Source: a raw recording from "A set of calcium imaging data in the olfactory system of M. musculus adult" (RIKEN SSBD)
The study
The authors use in vivo two-photon GCaMP imaging in adult mice, from sensory neurons to mitral/tufted cells, to compare activity during nasal airflow (natural breathing, artificial sniffing or continuous flow) and during odors at several dilutions.

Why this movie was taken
It is one trial of a series pairing guaiacol or acetophenone with periodic or continuous airflow. Here the labels indicate guaiacol 1:1000 with continuous airflow in place of sniff pulses; the odor itself may be pulsed. The cells are inferred to be mitral/tufted cells (dendrites in glomeruli); no structure is labelled. Both panels show the same 509 x 24 µm strip. Top: GCaMP fluorescence (gray, brighter when calcium rises). Bottom: dF/F against the mean of 47-52 s: black no change, red +30%, yellow +80%, white +150% or more, blue -25%, cyan -50%; blurred by 4 µm. Each frame averages 3 scans, 0.106 s apart, from 47.0 to 68.8 s of a 76 s recording. Odor onset is not recorded; about 54 s is inferred from sampled trials. Motion and bleaching are not corrected.

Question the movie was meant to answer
Does fluorescence along the strip change around odor delivery under continuous airflow, and if so where, when and in which direction?

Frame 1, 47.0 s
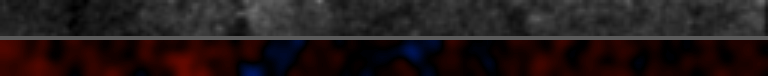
The strip probably crosses several glomeruli of the olfactory bulb, where mitral and tufted cells spread their apical dendritic tufts to receive glutamate from sensory axons. In the mouse, each glomerulus collects axons expressing one odorant receptor, so an odor normally drives a particular subset. Mitral/tufted output also depends on periglomerular and granule cell inhibition, so calcium can rise in one glomerulus while falling in another. Sniffing normally packages this input into pulses, partly because odor arrives in bursts and partly because many sensory neurons also respond to airflow pressure. Continuous flow removes that rhythm, and the trial asks what guaiacol then does to calcium in these dendrites.

At present the cells are in their pre-odor state, if onset is indeed near 54 s. GCaMP fluorescence is dim and grainy, with a few patches moderately brighter than their surroundings; these may be glomerular neuropil, although resting brightness also depends on expression and focus. Calcium lies close to its baseline mean, slightly above it over much of the strip and slightly below in a few small patches. Such weak, scattered deviations fit spontaneous activity, but also noise, slight tissue movement or early bleaching, so no glomerulus can yet be called active.

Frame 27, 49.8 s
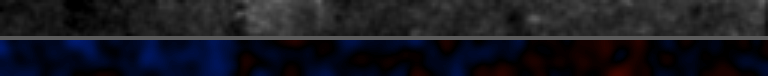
The mitral/tufted dendrites still appear to be in their unstimulated state, with calcium wandering within about 7% of baseline. At the end away from the brightest patch's far side, GCaMP fluorescence starts about 5% up, slips a few percent below its mean by 48.7 s, recovers near 49.0 s and is slightly low again at 49.8 s. In a stretch toward the other end it dips by about 6% from 47.7 to 48.0 s, returns by 48.2 s and is mixed afterwards. Because these stretches do not fall together, uniform bleaching is a poor explanation.

Each deviation is small, but dendrites within one stretch shift together over tens of micrometres, more than photon noise alone should give, whereas separate stretches vary almost independently. Some limits match the resting anatomy: the low region now ends near the border of the brightest patch, which itself rose briefly around 48.4 s. Dendrites sharing a glomerulus receive common input and are electrically coupled, so spontaneous, glomerulus-wide fluctuation is probable. Slight focus shifts would be expected to disturb neighbours together, and the patches barely move sideways. These swings set the background an odor response must exceed.

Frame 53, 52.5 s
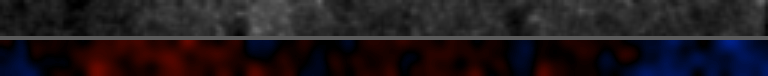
The dendrites still show no sustained response, but stretches of the strip take turns rising a few percent above baseline. The stretch before the brightest patch recovers from its earlier dip and is slightly up at 50.2 s, drifts back to slightly low, then rises by about 6% at 52.5 s. The brightest patch is briefly up at 50.6 s and again near 52.3-52.4 s, while a stretch toward the far end is up by about 7% at 50.0 s and by 4-6% from 51.4 to 52.0 s. The far end itself is mostly low, most clearly at 52.5 s.

These stretches span roughly 50-110 µm, about the size of one mouse glomerulus, whose median effective diameter is about 78 µm (PMC12686850). Most of them rise and fall across their whole width while neighbours do not, which supports glomerulus-wide spontaneous activity. Their staggered timing and the absence of any regular beat argue against one airflow-locked drive, as expected when continuous flow replaces sniff pulses; small focus shifts could still contribute. The latest rise resembles earlier swings, so it is probably still background unless it persists.

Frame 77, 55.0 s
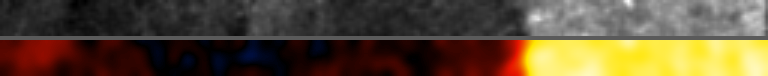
The mitral/tufted dendrites at the far end now respond strongly and almost together, as expected when guaiacol-activated sensory axons release glutamate and depolarisation opens their calcium channels. GCaMP there is slightly below baseline at 54.6 s, begins to rise at 54.9 s, first in the outermost half (about +17% against +6% beside the gap), and reaches roughly +105% in both halves at 55.0 s, far beyond any earlier swing. The 52.5 s rise before the resting-bright patch faded by 52.9 s, so it was indeed background.

The response fills about 160 µm and stops sharply at a dark gap, probably a glomerular border. That length could hold one large glomerulus or two neighbours; its two halves differed at 54.2 s and again at the start of the rise, which favours two. Fine features brighten in place, so tissue movement is an unlikely cause. Elsewhere calcium stays near baseline, even in the resting-bright patch, with only a small rise at the opposite end that needs to persist. Continuous airflow thus does not prevent a fast, selective response, though the odor may itself be pulsed.

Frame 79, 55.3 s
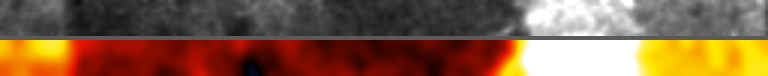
The far-end dendrites now split into two response units, confirming the suspicion of two neighbouring glomeruli. In the one beside the dark gap, calcium climbs past +150% by 55.1 s and stays there, beyond what the colour scale can follow. Its outer neighbour holds near its 55.0 s level at 55.1 s, then slips to roughly +70% by 55.3 s. The sharp line between them fits two sets of receptor input; the early sag could reflect briefer drive or periglomerular inhibition, which this signal cannot separate.

At the opposite end, the small earlier rise was real: the dendrites there reach about +50% at 55.1 s and +60-90% at 55.3 s, stopping sharply about 50 µm in. This later, weaker onset probably means less sensitive receptors or slower recruitment. A thin process at the edge of the gap also brightens, perhaps a dendrite serving the active glomerulus. Between these units calcium rises only slightly, possibly from out-of-focus light, and a spot in the resting-bright patch stays just below baseline.

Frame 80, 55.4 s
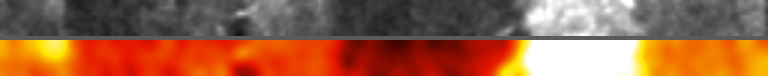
Dendrites through the middle of the strip now join the response, within about 0.1 s. The stretch next to the opposite-end unit and the neighbouring resting-bright patch climb from roughly +10-15% to about +35-40%, more than the pre-odor swings. The rise stops sharply at the patch's far border, while the roughly 110 µm beyond it, although closest to the strongest glomerulus, reaches only about +20%. Out-of-focus light from that glomerulus is therefore a poor explanation for this middle activity.

Recruitment is thus staggered: far end first, opposite end next, middle last. Later units probably receive input from less sensitive receptors, or are excited through slower local circuits; calcium alone cannot tell. A thin process at the patch edge more than doubles its fluorescence in the same step, in place and beside a dark hole that stays about as dark, which fits calcium entry better than a focus shift. Meanwhile the strongest glomerulus stays beyond +150%, and its outer neighbour sags further, to about +55%, so overall brightening is not the cause.

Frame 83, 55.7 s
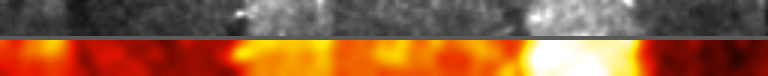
The glomeruli now follow separate time courses, so the middle recruitment of the last note was two responses. Dendrites in the resting-bright patch climb to about +60-70% by 55.5 s and hold, whereas the stretch beside the opposite-end unit peaks near +50% and falls to about +15-20% by 55.7 s. Across the patch's far border, the previously quiet dendrites are recruited last, reaching roughly +50% at 55.6 s and staying there.

The earliest responders are already declining. The outer far-end unit drops from about +55% to +10% within 0.3 s, and the opposite-end unit also weakens. So rapid a fall suggests that calcium entry has nearly stopped, through briefer receptor drive or periglomerular inhibition, although a focus shift could contribute. The strongest glomerulus dips to about +110-120% at 55.6 s, then partly rebounds, while its neighbours move in opposite directions. Guaiacol thus evokes a changing sequence across glomeruli, which uniform bleaching or brightening cannot explain.

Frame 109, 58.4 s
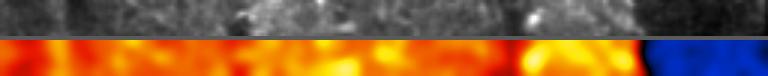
Calcium in most responding dendrites now beats every 0.6 s, although no such rhythm preceded the response. Guaiacol therefore probably arrives in pulses while the airflow stays continuous; mouse mitral/tufted cells are known to follow odor pulses (PMC9145232). The strongest glomerulus passes +150% on each beat until 57.6 s and falls between beats to about +64%, then +40% by 58.0 s. The opposite-end unit peaks almost with it, the stretch beside that unit 0.2-0.3 s later, and dendrites beyond the resting-bright patch 0.3-0.4 s later. Patch dendrites hardly beat, staying near +60-70%.

The seemingly opposed swings are therefore mainly fixed delays between glomeruli, which receptor kinetics or slower local circuits could produce. The two late stretches also grow, with peaks reaching about +60-75% and spots beyond the patch passing +100% at 58.0 s. Features brighten in place, so breathing-linked movement is an unlikely cause.

The outer far-end glomerulus turns from excitation to suppression: it falls below baseline by 56.1 s, stays about 16% down from 57.5 s and shows no beat. The drop stops sharply at its neighbour's border, so reduced receptor drive or local inhibition is more likely than bleaching.

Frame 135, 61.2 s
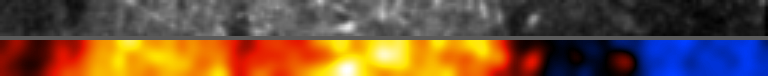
The strongest glomerulus adapts while the 0.6 s beat continues. Its peaks shrink from about +125% at 58.9 s to +97%, +84% and +64% at 60.6 s, and its troughs deepen to about +12%. The opposite-end unit peaks in step with it but stays near +45-50% each time, so a weakening odor supply is a poor explanation; receptor adaptation or growing inhibition within the strongest glomerulus is more likely. After the 60.6 s peak the strongest glomerulus sinks to baseline at 61.2 s and no new rise has begun, although the next beat is about due. Spots at its edges stay slightly raised, perhaps processes that keep or clear calcium differently.

The late stretches keep their delay. Dendrites beyond the resting-bright patch peak at about +70-80% when the strongest glomerulus is near its troughs, and spots there pass +110%. The stretch beside the opposite-end unit builds up instead of adapting, peaking near +78% at 60.3 s. The resting-bright patch eases from about +60% to +40% with only weak beating.

The outer far-end glomerulus stays flat at about 16-21% below baseline, consistent with lasting suppression. Swings of this kind, regular in time and fixed in delay, are not expected from focus shifts.

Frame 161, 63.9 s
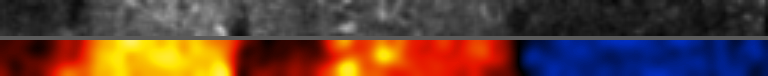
The beating has stopped: no rise follows in the strongest glomerulus where the next 0.6 s pulse was due, so odor delivery probably ended near 61 s. This glomerulus now passes from excitation into suppression, falling to about -10% by 62.1 s and staying at -10 to -14%, and the spots at its edges fade too. The outer neighbour is lowest, about -22%, near 62 s, then eases until the two are almost indistinguishable by 63.9 s. Inhibition, after-hyperpolarisation or loss of tonic receptor input could hold calcium low; in other mouse work such suppression usually came with less glutamate input (PMC8059884). Uniform bleaching fits poorly while other units stay bright.

In the resting-bright patch calcium decays gradually, from about +45% to +10-15% by 63.5-63.9 s. Beyond it the dendrites sink from about +72% to +40%, and their brightest spots weaken in place. The stretch beside the opposite-end unit instead stays near +70-85%, ending sharply at the patch. Such persistence without pulses suggests slow-adapting receptor input, odor that clears slowly, or sustained local excitation.

The rhythm's end in all responding units supports odor pulses rather than breathing or focus shifts as its source.

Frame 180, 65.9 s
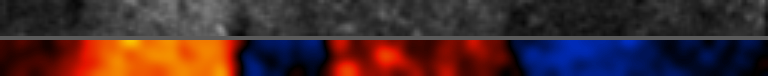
The glomeruli are leaving the response one by one, and the order partly follows their recruitment. At the far end, the outer glomerulus entered suppression first and is now released first: its dendrites climb from about -12% to -4%, while the formerly strongest neighbour stays near -14%. This renewed split supports separate units, each with its own inhibition or recovery of receptor input, and progressive bleaching cannot explain a rise.

Dendrites in the resting-bright patch are within a few percent of baseline from 64.7 s and dip to about -5% at 65.8-65.9 s. That may be the start of late suppression like the strongest glomerulus showed, but it lies within the pre-odor swings and needs to persist. The persistent stretch beside the opposite-end unit finally wanes, from about +75% to +50%, as its drive or stored calcium declines, and the opposite-end unit eases to below +10%.

Beyond the patch, dendrites weaken unevenly to about +18%, dipping around 65.3 s and rebounding at 65.6 s. Neighbouring units do not share that rebound, so it looks like local spontaneous activity of the pre-odor kind rather than a movement of the whole tissue.

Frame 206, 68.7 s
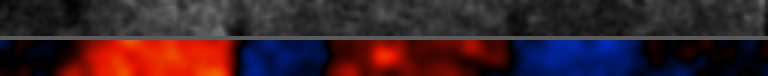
The outer far-end glomerulus is now essentially released from suppression: its dendrites fluctuate around baseline from 66.9 s, whereas the formerly strongest neighbour stays about 10-14% down. With one recovered, common bleaching cannot easily explain the other's low calcium; longer-lasting inhibition, slow after-hyperpolarisation or reduced receptor input could. The resting-bright patch returns to baseline at 66.3-66.6 s, then settles about 4-11% down, so a weak late suppression persists. 

The opposite-end unit reaches baseline by about 67.7 s. Its neighbour declines slowly from about +50% to +33%, with a brief dip to +25% at 68.5 s, probably as residual drive fades. Dendrites beyond the patch fall to about +10-15%, leaving a spot near +30%.

Guaiacol under continuous airflow was thus followed by glomerulus-specific pulsing, excitation, suppression and recovery. About 8 s after the last pulse-like peak several units remain displaced. The loss of the beat suggests that delivery had ended, but odor lingering in the nose cannot be separated from after-effects in the bulb.

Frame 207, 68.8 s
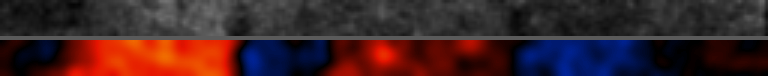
The glomeruli hold their separate calcium levels, with no new event in this last 0.1 s. Dendrites in the stretch beside the opposite-end unit lift slightly, to just under +40%, which completes the rebound from their brief dip near 68.5 s. This is no larger than frame-to-frame flicker, so their slow decline has not clearly reversed. The formerly strongest glomerulus remains about 10% down and the resting-bright patch about 6% down, while the outer far-end glomerulus stays around baseline.

In that persistent stretch, leftover calcium alone is an unlikely explanation. Calcium in the strongest glomerulus fell by most of its excess within half a second of its last pulse, so these dendrites probably still receive excitation, from lingering odor or from local circuits. The low units likewise probably remain under inhibition or reduced receptor input. The movie ends before they recover, so the full duration of either after-effect remains unseen.

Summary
Mitral/tufted dendrites, the inferred GCaMP-labelled cells, receive glutamate from sensory axons inside glomeruli, while local interneurons inhibit them. Each mouse glomerulus collects input from one receptor type, so neighbours can respond differently. Until 54.8 s calcium wandered within about 7% of baseline, mostly separately in each unit and without a sniff-like beat.

From 54.9 s the far-end dendrites rose, reaching about +105% at 55.0 s, the outer glomerulus slightly first, then split into two probable glomeruli. The inner one passed +150% by 55.1 s. The opposite-end unit followed by 55.3 s, the middle, including the resting-bright patch, by 55.4 s, and the stretch beyond the patch by 55.6 s.

Until 61 s most responding units then beat every 0.6 s, about ten times, probably following odor pulses. The strongest and opposite-end units peaked nearly together, the stretch beside the opposite end about 0.2 s later and the stretch beyond the patch about 0.3 s later. The strongest glomerulus adapted to a +64% last peak at 60.6 s, then stayed 10-15% low. The outer far-end unit fell below baseline by 56.1 s, reached about -22% near 62 s and recovered around 66.9 s. The resting-bright patch hardly beat, decayed, and ended a few percent low. The stretch beside the opposite-end unit built up to about +84% at 62.0 s and was still near +40% at 68.8 s. Inhibition and changing receptor drive could both shape these courses.

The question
Yes: calcium changes along the whole strip soon after the inferred odor onset, with place-specific timing and direction. The 47.0 s frame shows weak baseline variation; 55.0 s shows abrupt far-end excitation; 55.7 s shows most units raised while the outer far-end unit has nearly returned to baseline. At 63.9 s both far-end units are suppressed while two middle stretches stay excited, and at 68.8 s high and low units persist.

The movie answers where, when and which direction clearly. The link to guaiacol is strong but indirect: odor timing is unrecorded, yet a second guaiacol recording under continuous airflow repeats nearly every unit's course and beat, and an acetophenone recording drives a different pattern across the same strip. Focus shifts are unlikely, because lateral movement stayed below 1 µm and one unit remained flat while others beat. Airflow alone is an unlikely source of the beat: here it appears only during the response, whereas periodic-airflow recordings of the strip beat throughout baseline. An odor-free trial would still be needed to test the airflow switch itself.

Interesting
1. Neighbouring far-end units switch from excitation to suppression about 5 s apart, and the first suppressed recovers first. In the compared guaiacol trial with periodic airflow, the outer unit's airflow beat disappears during its suppression, so its drive or output is strongly blocked. I am confident of the difference, not of its cause; suppression in other mouse glomeruli usually accompanies reduced glutamate input (PMC8059884). Imaging sensory axons and dendrites together, with local GABA receptor block, would separate inhibition from lost receptor input.

2. The stretch beside the opposite-end unit peaks near +50% at 55.5 s, falls to about +17% by 55.8 s, then builds up over successive beats and outlasts the others. Slow receptor input, slowly clearing odor or recurrent excitation could sustain it. Confidence in the course is high, as the second trial repeats it; confidence in the cause is low. Measured odor timing and glutamate-sensor imaging would test this.

3. Between 56 and 61 s, glomeruli follow the same 0.6 s beat with fixed delays of up to about 0.3 s, so odor pulses leave a glomerulus-specific timing pattern even without sniff pulses. Receptor kinetics or local circuits could set the delays. Confidence in the delays is high. Recording odor concentration at the nose, varying the pulse interval and imaging the axons would show where they arise.

